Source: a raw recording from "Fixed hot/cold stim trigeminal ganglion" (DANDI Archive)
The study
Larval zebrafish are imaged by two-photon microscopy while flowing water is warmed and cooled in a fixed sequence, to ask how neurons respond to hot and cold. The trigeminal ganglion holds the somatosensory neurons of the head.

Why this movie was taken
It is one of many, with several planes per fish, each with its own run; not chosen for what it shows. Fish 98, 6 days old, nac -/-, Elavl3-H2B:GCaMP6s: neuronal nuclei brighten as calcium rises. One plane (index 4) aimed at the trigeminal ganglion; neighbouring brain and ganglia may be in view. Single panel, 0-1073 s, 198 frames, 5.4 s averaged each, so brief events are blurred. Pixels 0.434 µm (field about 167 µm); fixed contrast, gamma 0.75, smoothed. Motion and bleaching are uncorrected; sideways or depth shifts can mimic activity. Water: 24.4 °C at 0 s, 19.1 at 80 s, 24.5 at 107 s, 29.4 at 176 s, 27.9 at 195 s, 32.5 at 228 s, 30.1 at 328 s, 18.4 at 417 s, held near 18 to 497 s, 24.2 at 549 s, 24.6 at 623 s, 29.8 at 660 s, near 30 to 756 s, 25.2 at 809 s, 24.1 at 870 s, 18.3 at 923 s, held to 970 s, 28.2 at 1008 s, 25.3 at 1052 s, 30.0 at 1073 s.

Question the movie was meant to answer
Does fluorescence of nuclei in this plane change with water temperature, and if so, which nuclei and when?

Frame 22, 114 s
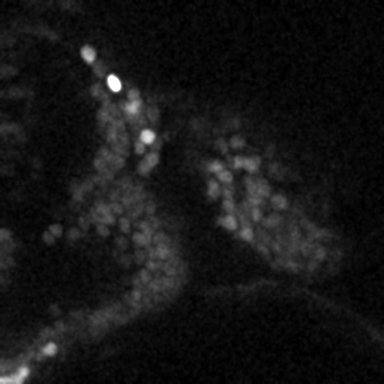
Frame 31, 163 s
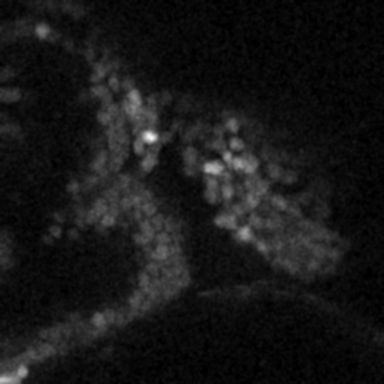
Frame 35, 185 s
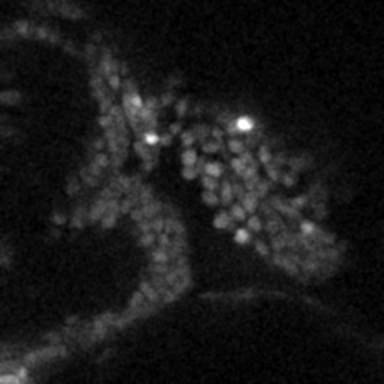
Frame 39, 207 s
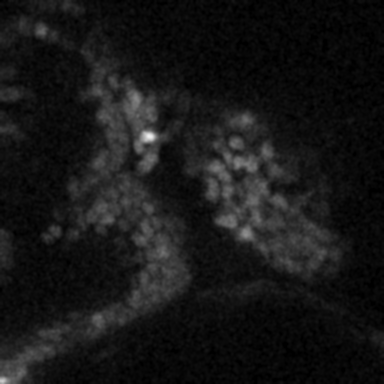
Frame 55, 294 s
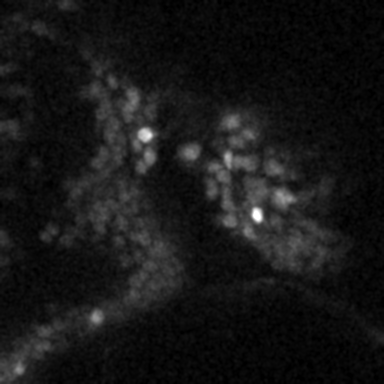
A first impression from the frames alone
A cold-associated cell rises in all three coolings and falls before rewarming in the two long holds. Seen: this nucleus stands out at 71-87 s, 398-447 s and 926-948 s, each time near 18-21 °C, and is an outline by 501 s and 964 s. In the last episode the adjacent nuclei and the plane are nearly steady. Inference: it may report the step into cold and adapt, rather than encode absolute cold. Repetition in three of three coolings makes it the most consistent cold candidate. Caution: the plane also relaxes during cold holds, most clearly between 458 and 490 s, so part of the apparent adaptation there could be focus.

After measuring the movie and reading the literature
A cell signals cold arriving, then quiets down
One nerve cell beside a young zebrafish's hindbrain lit up in all three coolings below about 21 °C, and in the one long cold period where the picture stayed in focus it faded within about 40 seconds although the water stayed cold.

Three tests this claim needs could not be run: behaviour was not recorded, the cell has no ganglion or brain marker, and no cold steps of different rate or length were given. A fourth came out indecisive: the fall in the second hold could not be matched for depth.

What is seen is one thin nucleus in a small cluster beside the hindbrain wall. It is a dim outline at 24 °C and bright in 3 of 3 coolings, climbing from about 0.12-0.18 to 0.53, 0.72 and 0.66. This plane sinks as the water cools, so each bright frame was compared with the warm frames nearest in neighbour brightness and tissue texture: all 27 matches were dimmer. In the third hold, with water at 18 °C, touching nuclei steady and texture constant, it falls from 0.66 to 0.16 in 38 s, and late frames stay below closely matched early ones. In the second hold it also falls, but partly through focus, and activity lasts to about 490 s.

The reader proposed that it reports the step into cold and adapts rather than absolute cold. Fading is supported in 1 of 2 holds. 'Step' needs narrowing: in the one steep ramp, 30 to 18 °C at constant rate, the cell ignores 26 to 23 °C at usable depth and starts near 21 °C. A threshold followed by fading fits; cooling rate alone does not. The decay (17 s, bootstrap 15-19) is twice as slow as two of the cell's other decays (about 8.5 s), suggesting waning activity instead of one burst, from few points. What makes it fade is untested.

Could the processing create it? Averaging 13 raw frames into 5.4 s hides burst structure and blurs timing; smoothing mixes a little light from neighbours; fixed contrast clips only the cold-2 peak. None produces a rise and fall in one nucleus while touching ones are steady. Single-plane excerpting is the real hazard, handled by matching above.

Repetition is modest. A separate run one plane up shows the same spot brightening at 435 s, in 1 of 3 coolings, the others being out of depth. Other fish give 0 of 2 clean matches: four weaker points in all have the shape, two with steady surroundings.

The record reports no responses. The nearest work opened, on mouse lamina I neurons, already shows threshold, rate-independence and decline in steady cold. What remains new is a single larval zebrafish example of a known kind.

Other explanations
1. Depth or sideways shift alone (about 5%): matched frames argue against it for all three rises and for the cold-3 fall. It is not excluded as a contributor to the cold-2 fall.
2. One brief burst plus slow nuclear GCaMP decay (about 15-20%): cold-3 decay is twice as slow as two reference decays, but these rest on 4-5 points each, and rewarming may speed the first.
3. Movement- or arousal-linked activity with cold provoking movement (about 15%): cannot be tested, no behaviour recorded. Small events at 838-844 s (24.7 °C, 0.24) and 893 s (21.9 °C, 0.27) show the cell is not silent outside cold.
4. Indicator brightening in cold (<3%): neighbours do not brighten; signal falls at constant temperature.
5. Tonic absolute-temperature cell: contradicted by cold 3 (1 hold); cold 2 alone would allow a partly tonic component.
6. Pure cooling-rate cell: contradicted by the silent 26-23 °C part of the one steep ramp; peaks come 8-18 s after the water stops cooling, though tissue may lag the probe.

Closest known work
Nearest: PMC8374708 (opened by passages), mouse lamina I projection neurons: cooling responses decline within seconds of a stable cold temperature, thresholds mostly 22-27 °C, response size not affected by cooling rate. Same: transient cold response, threshold, rate alone not decisive. Differs: mouse spinal cord, much faster ramps, many cells. Left as new: only that one larval zebrafish head neuron shows a similar pattern.
PMC10641456 (opened by passages): Drosophila larval cool cells respond more to steeper cooling; this cell ignores the same rate above about 22 °C.
PMC7468449 (opened by passages): review; TRPM8 is activated between 25 and 18 °C, a possible transducer only.
PMC7758484 (opened by passages): corneal cold thermoreceptors with trigeminal somata; passages give no adaptation kinetics.
PMC13121368 (opened by passages): zebrafish activity mapping, no cold response.
Zebrafish hot/cold papers recalled from memory were not found in the open collection and were not used.

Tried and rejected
Against the reading: (a) cold-2 fall could not be matched for depth. (b) A broad ring around the cell changed by more than my 8% steadiness limit at cold 3 (early-to-late ratio 0.93), so the target itself fails that automatic test, although its touching neighbours and the brain strip are steady. (c) The circular-shift test ranks the true alignment 1 of 85, but with three coolings it is weak. (d) In the screen of early-hold transients the best score is 0.299 against 0.071 sign-reversed in this plane, but there are more sign-reversed peaks (24) than real ones (7), so only the top hit counts; in planes 3 and 2 the sign-reversed maxima (0.163, 0.118) exceed the real ones (0.099, 0.061), and fish 50 has 32 sign-reversed peaks against 7. (e) Another point in this plane, (88,89), also meets the shape rule (2 of 89 points), at the edge of the brain; not pursued. (f) Small events at 22-25 °C.
Also rejected: whole-field registration in warm frames (plane changes depth); texture similarity referenced to frames 172-175 for cold 3 (circular); the 'top' bright cell as a cold cell (bright at 25-26 °C too). My earlier count of three supporting movies was too generous and is withdrawn.

